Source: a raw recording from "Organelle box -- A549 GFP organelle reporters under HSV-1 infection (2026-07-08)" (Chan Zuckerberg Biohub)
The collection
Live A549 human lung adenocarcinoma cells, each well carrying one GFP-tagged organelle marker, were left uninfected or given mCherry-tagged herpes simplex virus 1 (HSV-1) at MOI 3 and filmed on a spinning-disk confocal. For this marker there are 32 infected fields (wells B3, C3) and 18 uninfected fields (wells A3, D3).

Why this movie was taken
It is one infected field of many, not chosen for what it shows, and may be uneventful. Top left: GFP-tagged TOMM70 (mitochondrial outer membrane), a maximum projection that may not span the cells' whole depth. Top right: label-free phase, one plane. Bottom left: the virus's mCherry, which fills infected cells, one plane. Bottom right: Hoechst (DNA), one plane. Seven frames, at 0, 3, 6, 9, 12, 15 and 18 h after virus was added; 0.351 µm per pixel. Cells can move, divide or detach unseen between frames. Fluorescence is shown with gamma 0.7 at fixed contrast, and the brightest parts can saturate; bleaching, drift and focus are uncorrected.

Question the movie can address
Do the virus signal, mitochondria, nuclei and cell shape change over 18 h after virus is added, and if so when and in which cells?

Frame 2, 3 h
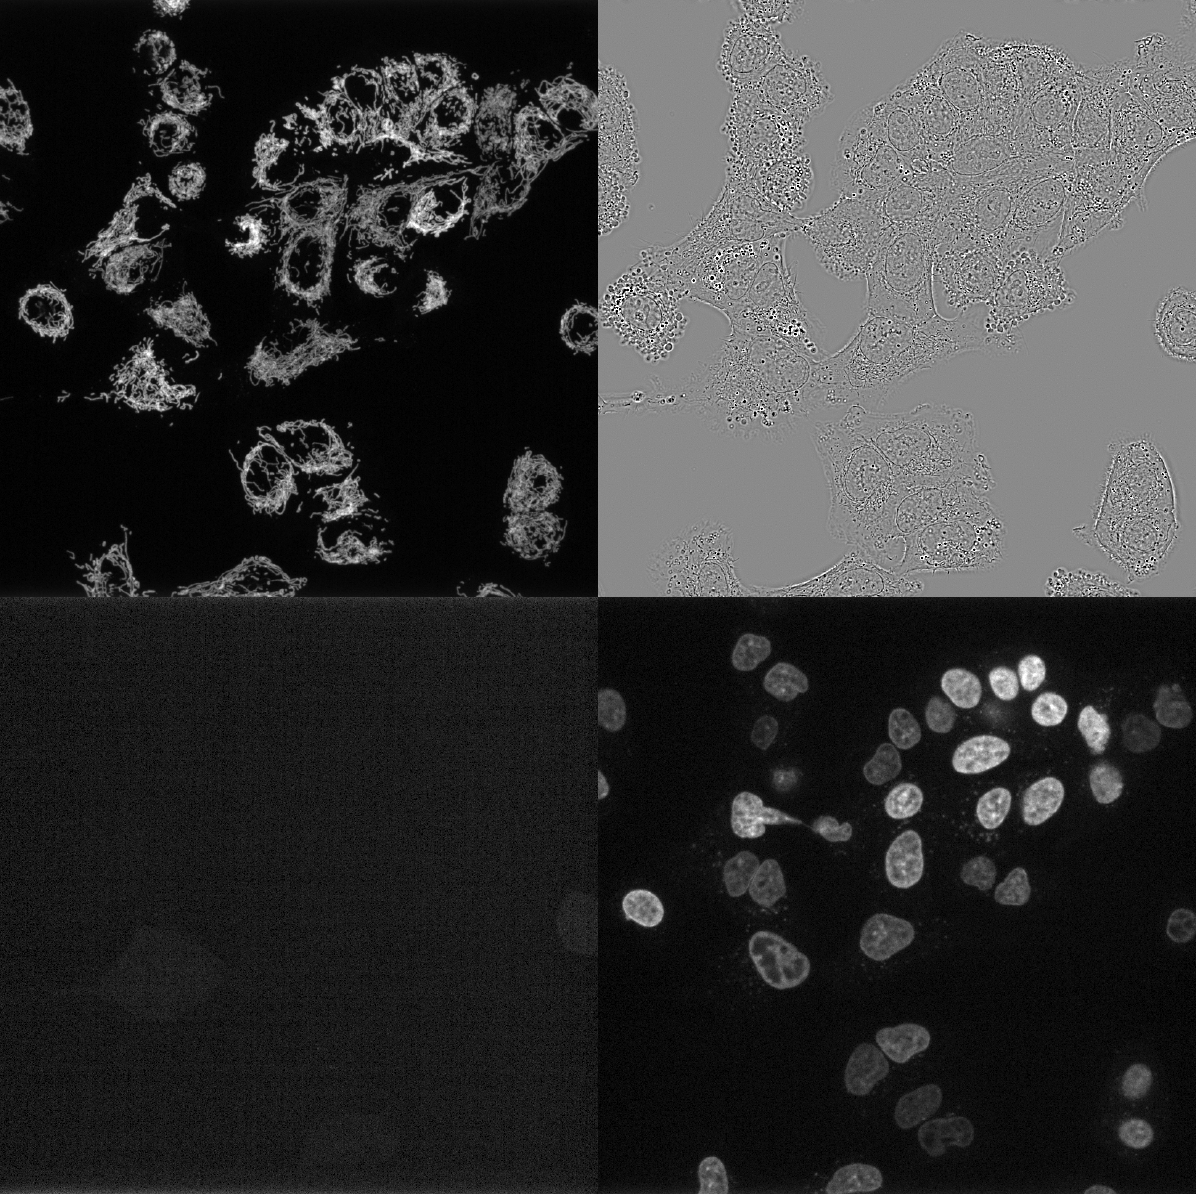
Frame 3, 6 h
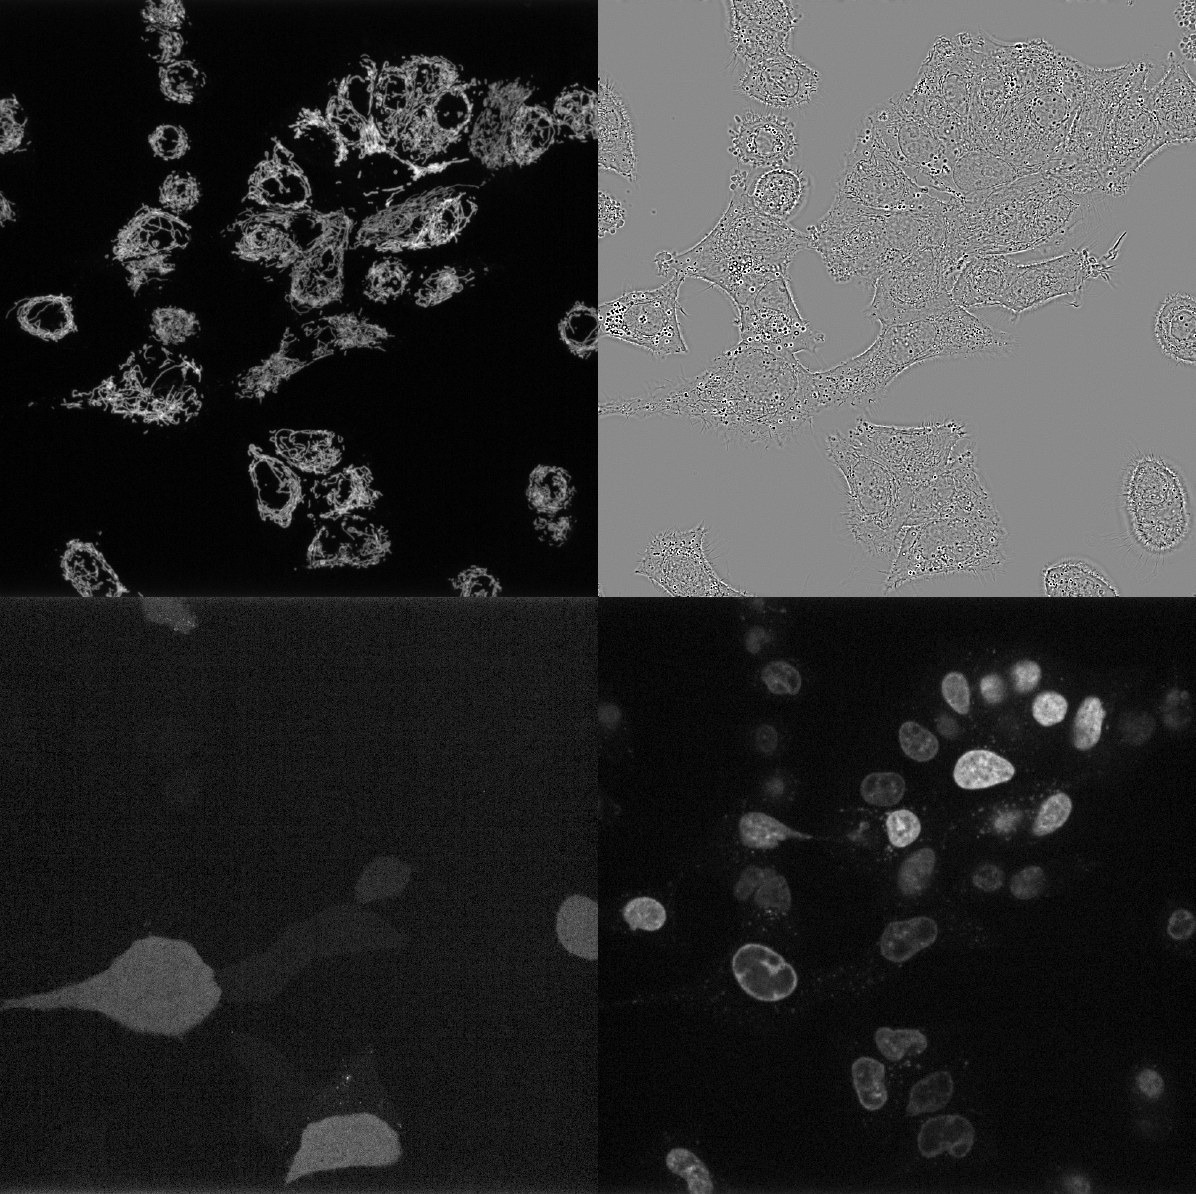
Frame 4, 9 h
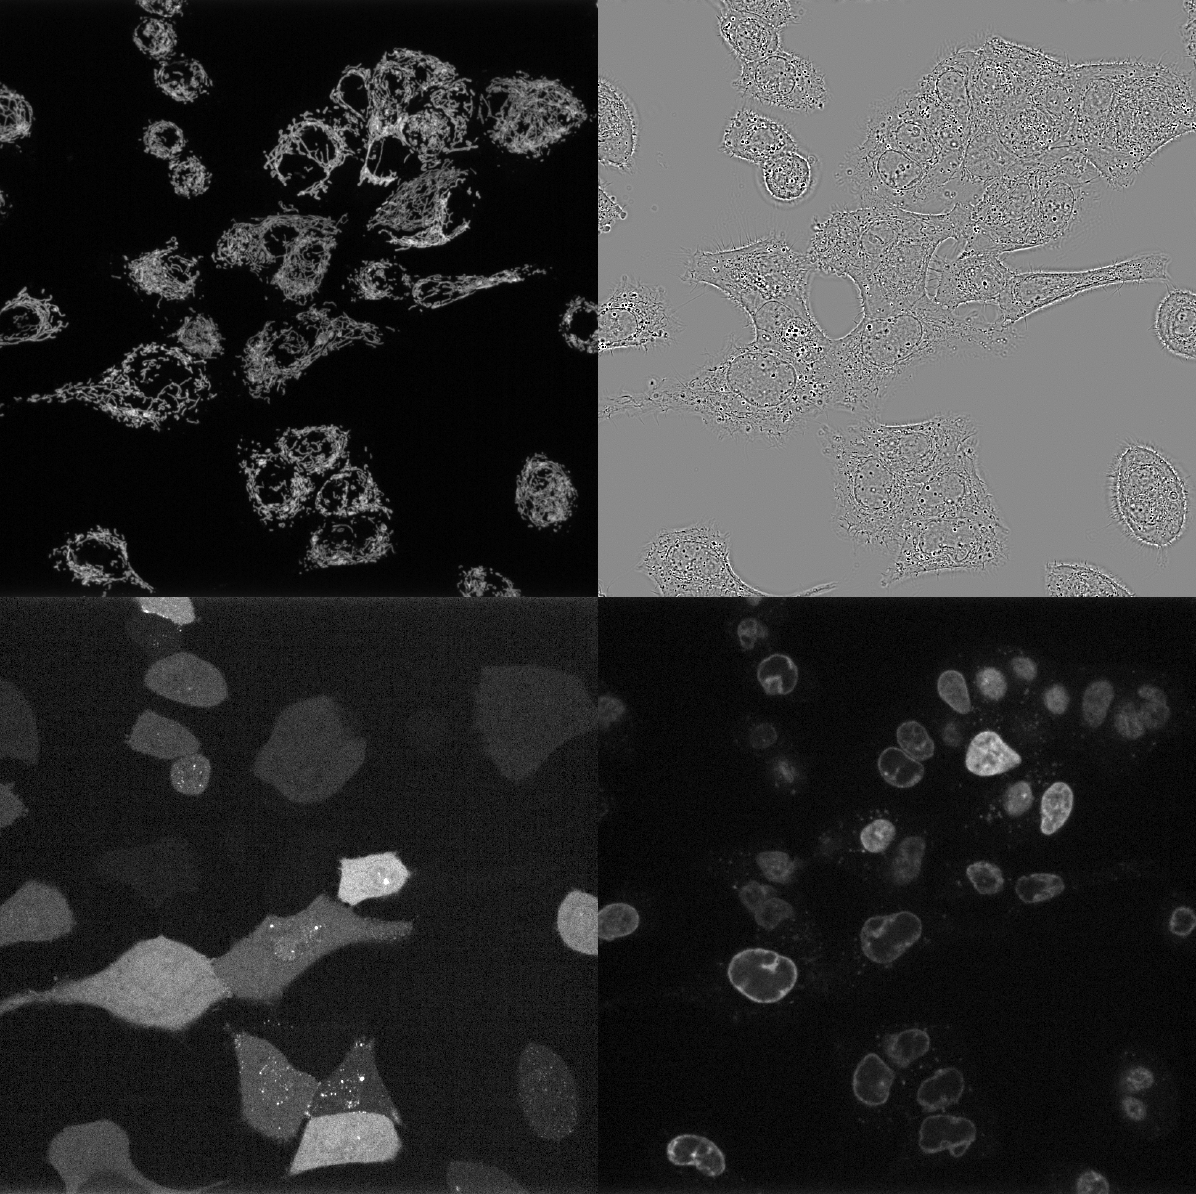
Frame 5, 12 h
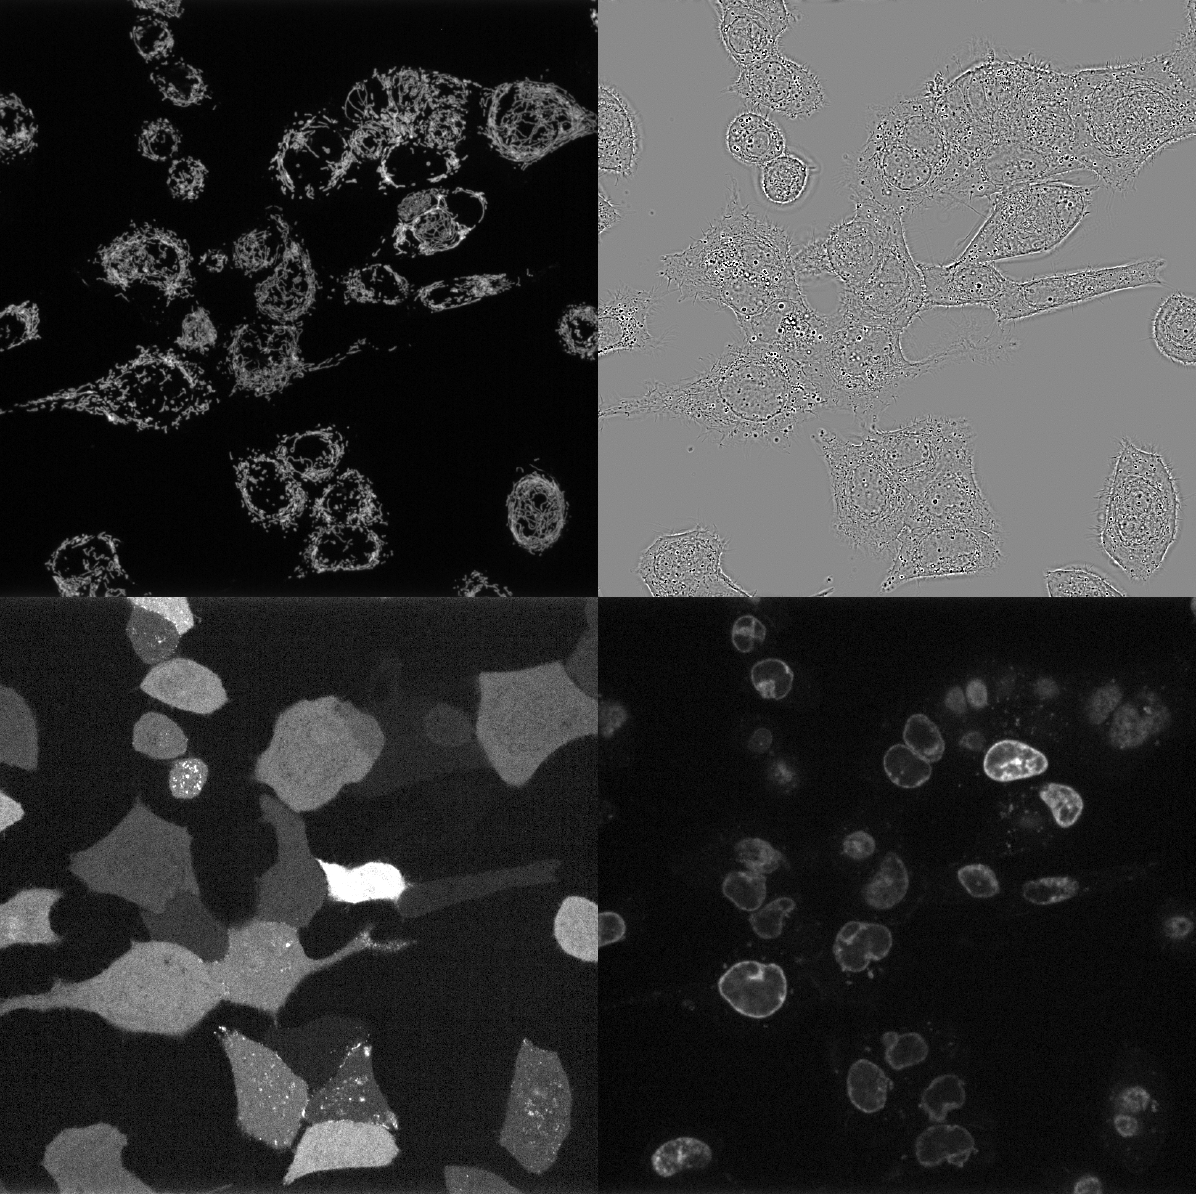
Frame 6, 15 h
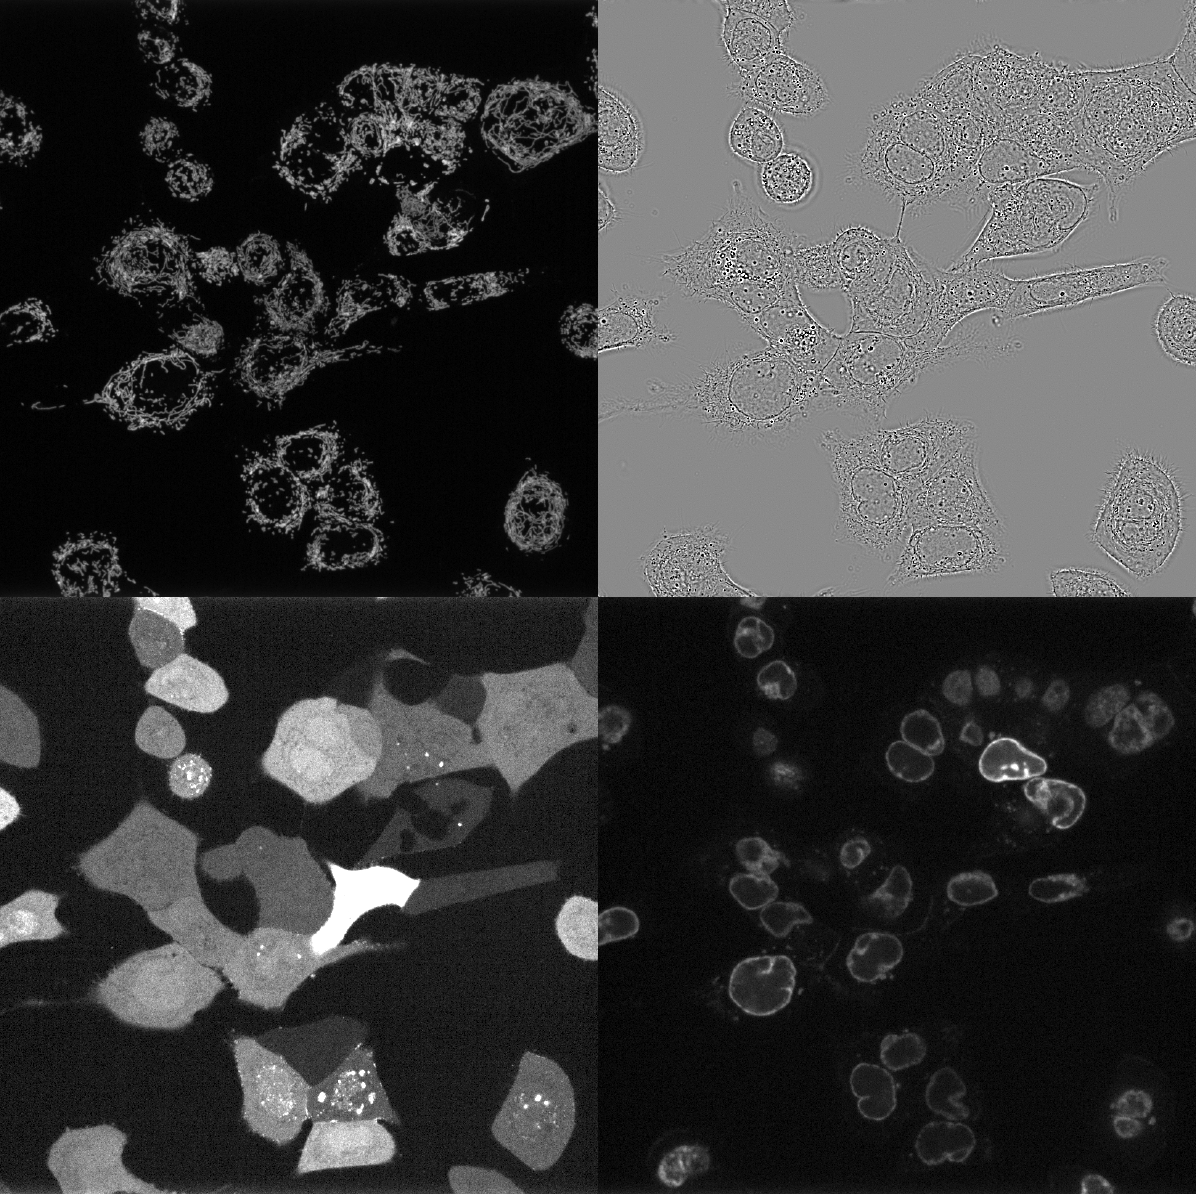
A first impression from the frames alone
Three groups of neighbouring cells appear to merge within the same 3 h window. Frames: networks that were separate at 6 h become single evenly filled mCherry bodies with two or three nuclei by 9 h, and long mitochondria form one cage around all the nuclei by 12 h. Notes: nuclei in the pairs move from about 19 to about 10 µm apart, and uninfected fields keep separate networks. Established: strong cell fusion is not typical of most wild-type HSV-1 but marks syncytial mutants. Inference: viral glycoproteins fuse these cells early, while their mCherry is only moderate. Shared cytoplasm is not proven by one mCherry plane.

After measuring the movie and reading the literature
Some herpes-infected lung cells seem to fuse
Between about 6 and 9 hours after herpes virus was added, three groups of neighbouring lung cells in this field seem to join into bodies with two or three nuclei, one shared mitochondrial cage and a near-even fill of viral red protein; at 12 h, 11 of 28 close nuclear pairs in four infected fields look shared against 0 of 10 in two uninfected fields, but no membrane was labelled.

The tests that would prove shared cytoplasm, a membrane label and photobleaching, cannot be run on these data. What follows is strong but indirect.

Herpes simplex virus carries its own membrane-fusion machinery, and some strains make infected cells fuse. The first reader proposed this at three places between 6 and 9 h. All three show the described change. At the lower right, two networks with a clear gap at 0-6 h become one at 9 h and one cage around both nuclei at 12 h, while the nuclei move from 19 to about 10 µm apart. The left-flank pair does the same, though it began 13 µm apart. At the upper right three networks become one. Viral mCherry is near-even in each body for three or four frames (cytoplasm ratios 1.0-1.3).

Does it belong to infection? I scored close nuclear pairs from mitochondria and phase with labels hidden. At 12 h, 11 of 28 infected pairs in four fields looked shared against 0 of 10 in two uninfected fields (p 0.037; p 0.066 without this field). At 0 h the same infected fields gave 1 of 21. On unblinding, all 11 shared pairs had mCherry within 1.18-fold, while 10 of 12 separate infected pairs differed 1.44-fold or more. The masking was imperfect, since I had seen the fields, and pairs within one body are not independent.

Several measurements went against the reading. Two separate cells here reached equal mCherry by chance, and a C_3_8 pair that looked joined at 9 h had a sharp border by 15 h. At 15 h neighbour controls overlap the bodies. Nuclear crowding did not differ between infected and uninfected fields. The maximum projection could stack two networks into a false cage; single-plane mCherry and the uninfected controls argue against this but do not exclude it at every site. mCherry appeared in these bodies only at 9 h, so earlier separateness is inferred from mitochondria and phase, and the shared window is as coarse as the sampling.

I put fusion of some infected neighbours at about 87%. That viral glycoproteins drive it is inferred from established virology. A syncytial mutant is not shown: the record gives no strain, 12 of 28 infected pairs scored separate, and published isolates range from strong to slight fusion, though fusion is called rare.

The nearest opened paper, PMC10675736, already shows HSV-1 syncytia with gathered nuclei in fixed cells. What remains new is a live example with mitochondria visible. Its practical use is a warning: per-nucleus organelle measurements in the four infected fields examined may mix single cells with fused ones.

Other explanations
Overlap or tight packing of unfused cells with matching mCherry (about 8%). For: the maximum projection can lay one network over another and so fake a shared cage; chance mCherry matches exist; touching fraction from 9 h is 0.16-0.42 infected v 0.20-0.33 uninfected. Against: single-plane mCherry is also near-even, in 11 of 11 shared pairs at 12 h; uninfected cells seen in the same projection score 0 of 10.
Pre-existing binucleate cells, lobed nuclei or failed division (about 5%). For: 1 of 21 at 0 h in infected fields and 1 of 11 uninfected at 0 h score shared; pair 30 may be one lobed nucleus cut in two by segmentation; C_3_8 has multilobed nuclei at 3 h. Against: 3 of 3 main sites separate at 0-6 h.
Fusion from without by input virus: a different route to fusion, not an alternative to it (about 5% as the route here). For: MOI 3; a C_3_8 body with several nuclei by 6 h. Against: 3 of 3 main sites change at 6-9 h as viral mCherry appears.
Focus or drift artefact (under 1%): neighbours in the same frames stay separate.

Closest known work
Nearest: PMC10675736, opened in passages. HSV-1 HB94 strongly fuses cells and the nuclei gather on one plane in syncytia; HN19 fuses only a small portion. Same phenomenon, including nuclear gathering and strain dependence. Differs: fixed cells, ZO-1 stain, 24 h, low MOI; A549 is listed but I did not establish for which assay. Left as new: only the live sequence with mitochondria in A549.
PMC5962101, opened in passages: says fusion rarely occurs in HSV-1 infections; gB, gK, UL20, UL24 variants or salubrinal give syncytia in Vero cells, fixed at 12-18 h.
PMC13556964, opened in passages: review of syncytium-forming HSV-1.
PMC10892784, opened in passages: hyperfusogenic ANG gB in a virus-free assay.
PMC7948757, opened in passages: HSV-1 organelle remodelling including mitochondria; no syncytia in the passages returned.
PMC2453120, PMC3131258, not opened, abstracts only: fusogenic oncolytic HSV-1.

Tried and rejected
Automated nearest-neighbour and touching-nuclei fractions did not separate infected from uninfected fields: closeness alone is not evidence.
Largest mCherry step along a line, 12 and 15 h: upper right 1.09, 1.19; left flank 1.16, 1.21; lower right 1.40, 1.98 (spots); clear borders 2.09, 1.85 and 3.31, 3.03; but a border to a paler third cell gave only 1.21, 1.30 and a matched separate pair 1.14, 1.44. Not diagnostic alone.
mCherry equality at one time was rejected as proof after two counterexamples.
Masked scoring was imperfect: I had already seen these fields, recognised several main-field and uninfected pairs, and infected cells look different at 12 h; the 0 h round is less exposed to this. Pairs came from automated segmentation, at most 8 or 6 per field. Counting every unclear pair as shared still leaves 16 of 28 infected at 12 h v 6 of 33 uninfected at 0, 12 and 18 h pooled; pooled times repeat the same cells.

